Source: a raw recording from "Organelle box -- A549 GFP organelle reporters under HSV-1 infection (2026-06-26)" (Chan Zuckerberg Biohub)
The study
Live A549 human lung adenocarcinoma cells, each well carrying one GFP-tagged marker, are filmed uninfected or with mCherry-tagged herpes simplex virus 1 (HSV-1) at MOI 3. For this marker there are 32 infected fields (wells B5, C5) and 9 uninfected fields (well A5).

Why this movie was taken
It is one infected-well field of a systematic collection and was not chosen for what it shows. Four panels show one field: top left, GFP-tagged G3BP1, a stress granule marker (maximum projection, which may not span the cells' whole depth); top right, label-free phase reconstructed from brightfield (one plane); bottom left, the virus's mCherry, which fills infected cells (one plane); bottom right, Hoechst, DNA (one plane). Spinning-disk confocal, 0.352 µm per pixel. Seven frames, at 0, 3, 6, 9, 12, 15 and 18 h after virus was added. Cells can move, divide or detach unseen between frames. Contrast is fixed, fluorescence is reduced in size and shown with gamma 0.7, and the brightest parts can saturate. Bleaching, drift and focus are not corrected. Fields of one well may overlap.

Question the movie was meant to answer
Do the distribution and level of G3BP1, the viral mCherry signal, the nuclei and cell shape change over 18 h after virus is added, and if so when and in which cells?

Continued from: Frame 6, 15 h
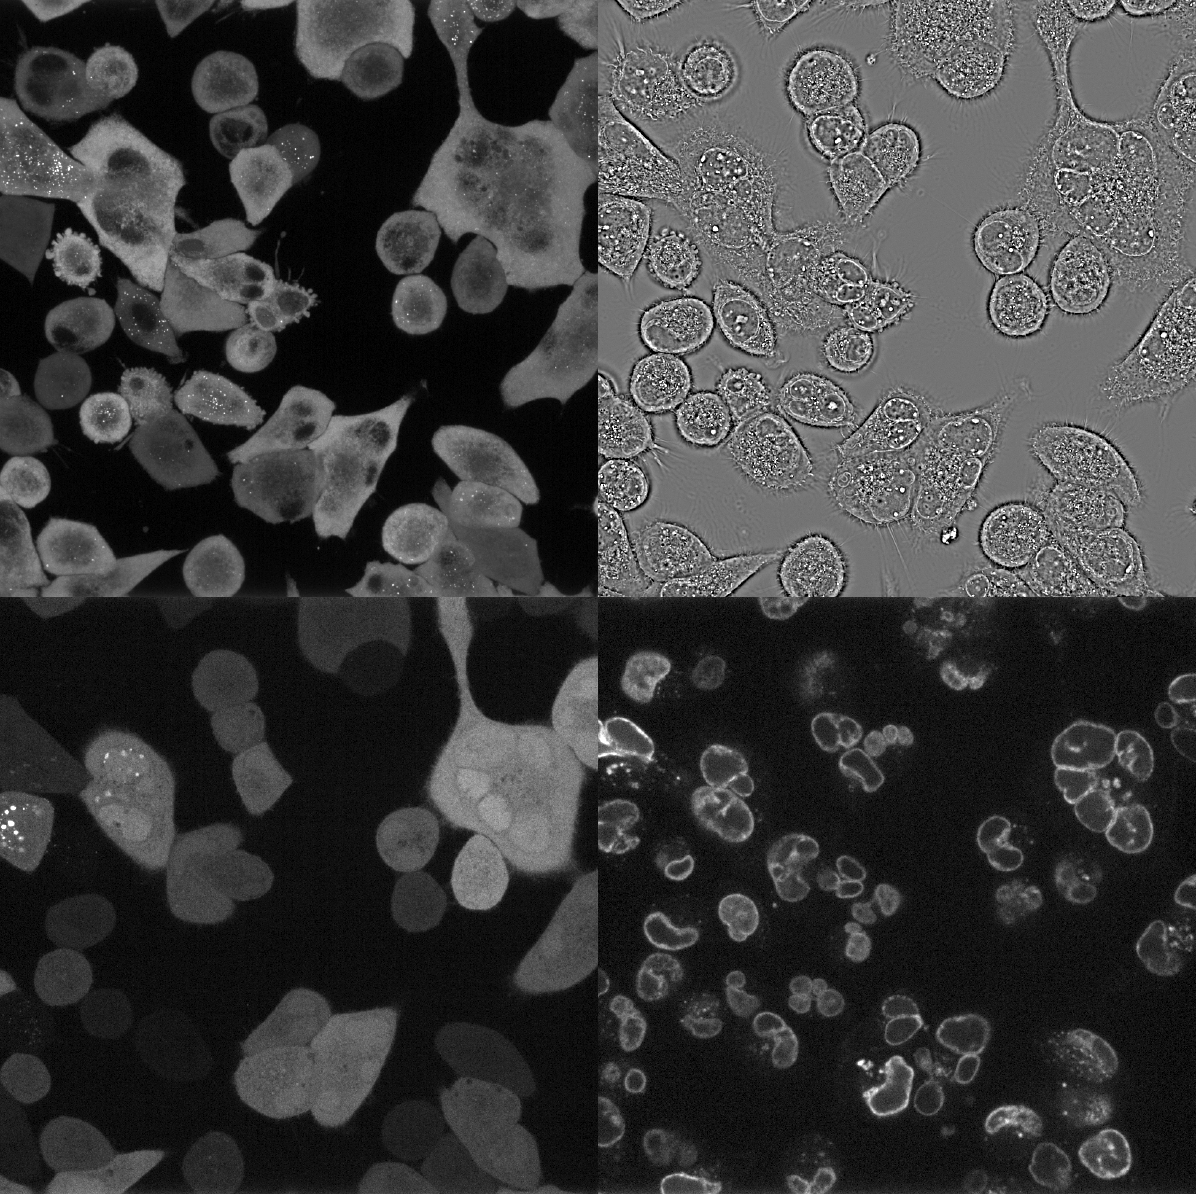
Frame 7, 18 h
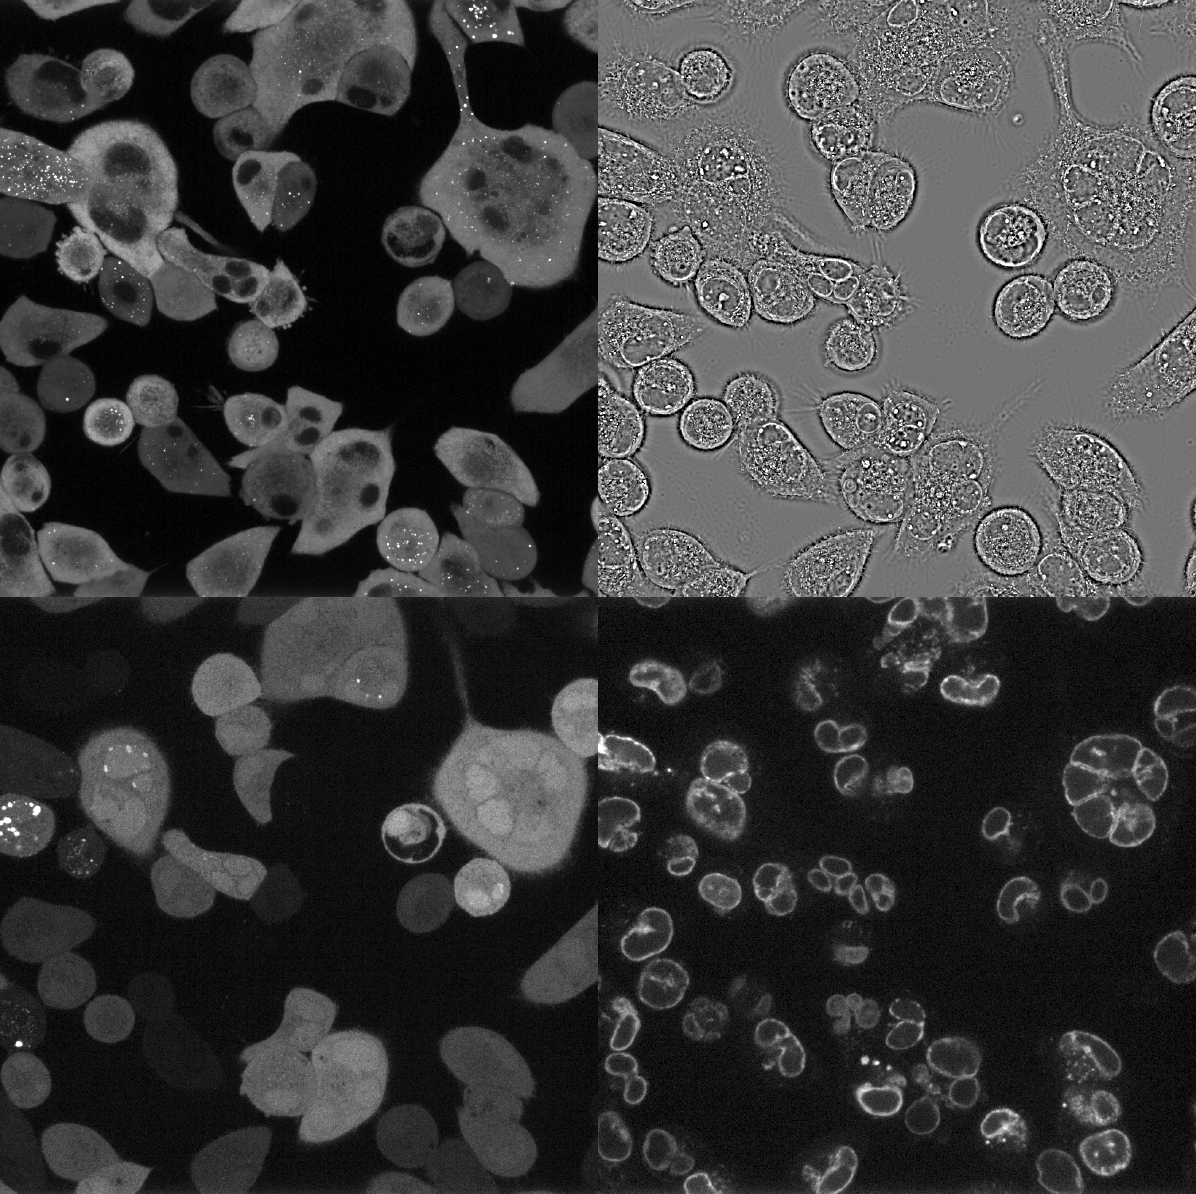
Infection is still advancing, and strong viral expression no longer guarantees diffuse G3BP1. The syncytium, among the brightest mCherry cells, now carries many small G3BP1 puncta: those first seen in its upper arm at 15 h have been joined by many through the body, about forty in all against ten, with no mCherry counterpart. Late stress-granule assembly or other G3BP1 aggregates could explain them, so suppression, if present, is incomplete or temporary there. The weakly positive cell at the left edge is now densely dotted and a modestly positive rounded cell near the lower edge has gained prominent condensates, while the reporter-negative spindle-shaped cell keeps its own. Several other bright cells still show few or no prominent dots.

Viral mCherry has risen sharply in the large cell near the upper edge and its neighbour, whose border remains visible. The large cell now shows several nuclear gaps in G3BP1, so it is probably multinucleate too, though the field cuts it off. The stalked syncytium has rounded, with about five hollow nuclei packed into a rosette, so it has compacted rather than recruited more cells.

One positive round cell beside it has degenerated: dark spaces exclude both G3BP1 and mCherry, leaving a bright rim around a dense centre, and its Hoechst profile is smaller. Vacuolation during virus-induced death is likely, though unproven.

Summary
G3BP1 is a soluble cytoplasmic RNA-binding protein that, in other work, condenses into stress granules when translation initiation stalls. At 0 h it was diffuse in a nearly confluent sheet with many already lobed nuclei. By 3 h cells were contracting and rounding, before any viral mCherry was visible. At 6 h mCherry was barely detectable in a few cells, while bright G3BP1 dots appeared in other, reporter-negative cells. By 9 h viral expression had spread, and separate neighbours had become a syncytium of about five nuclei, with a second, smaller fusion likely. From 12 to 18 h mCherry rose and reached lagging cells, gaps persisted, and many nuclei became hollow with Hoechst at the rim, probably because replication compartments displaced chromatin (PMC5473834). Condensates came and went: one dotted cell probably cleared its dots as mCherry appeared, whereas the syncytium gained puncta from 15 h, and one positive cell had vacuolated. Viral suppression of granules that is partial or stage-dependent would fit, but was not tested.

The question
The movie answers much of it once uninfected fields are compared. Viral mCherry rises from detection at 6 h to widespread expression at 15 and 18 h, unevenly between cells. Cell shape changes from 3 h, in cells that later express and cells that never visibly do: cell cover falls from about 91 to 54% here, while uninfected, initially sparser sheets fill in. Rim-bright nuclei increase from 6 to 9 h and are essentially absent in uninfected fields, though lobing is a shared baseline. G3BP1 dots appear at 6 h, mainly in reporter-negative cells, and by 12 to 18 h also in some positive ones; their density per cell area rises about fourfold, against none in uninfected fields. Mean G3BP1 signal in cells falls by about 40%, against 5 to 15% uninfected, so bleaching alone does not explain it; protein loss, reduced expression and rounding out of the projected depth remain possible. These changes therefore go with virus addition, but which reporter-negative cells are infected is unknown, and three-hour gaps make tracking uncertain.

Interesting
1. Persistent condensates without reporter. The spindle-shaped cell kept dots from 6 to 18 h with mCherry at background. It could be stalled in infection or stressed as a bystander. In spreading HSV plaques, cells at the earliest stage shut off translation and later recover it (PMC6070287), so dots before reporter could mark that phase. The pattern is fairly sure, its cause unknown. Stain for ICP4, phospho-eIF2α and eIF3, and repeat in PKR-knockout cells.

2. Late puncta in the syncytium. G3BP1 dots appeared in its upper arm at 15 h and multiplied from about ten to forty by 18 h despite strong viral expression, so any suppression may fail late, or G3BP1 may aggregate. Their presence is quite sure, their identity is not. Test for poly(A) RNA and dispersal by cycloheximide, and compare with the known granule response when vhs is missing (PMC6821131).

3. Nuclear rosette and separate mCherry puncta. The syncytium's hollow nuclei gathered into a tight ring by 18 h, perhaps through microtubule motors; the clustering is sure. Nocodazole or dynein inhibition would test this. Other positive cells formed mCherry puncta without matching G3BP1, possibly lysosomal or aggregated reporter, a tentative idea that LAMP1 staining could check.

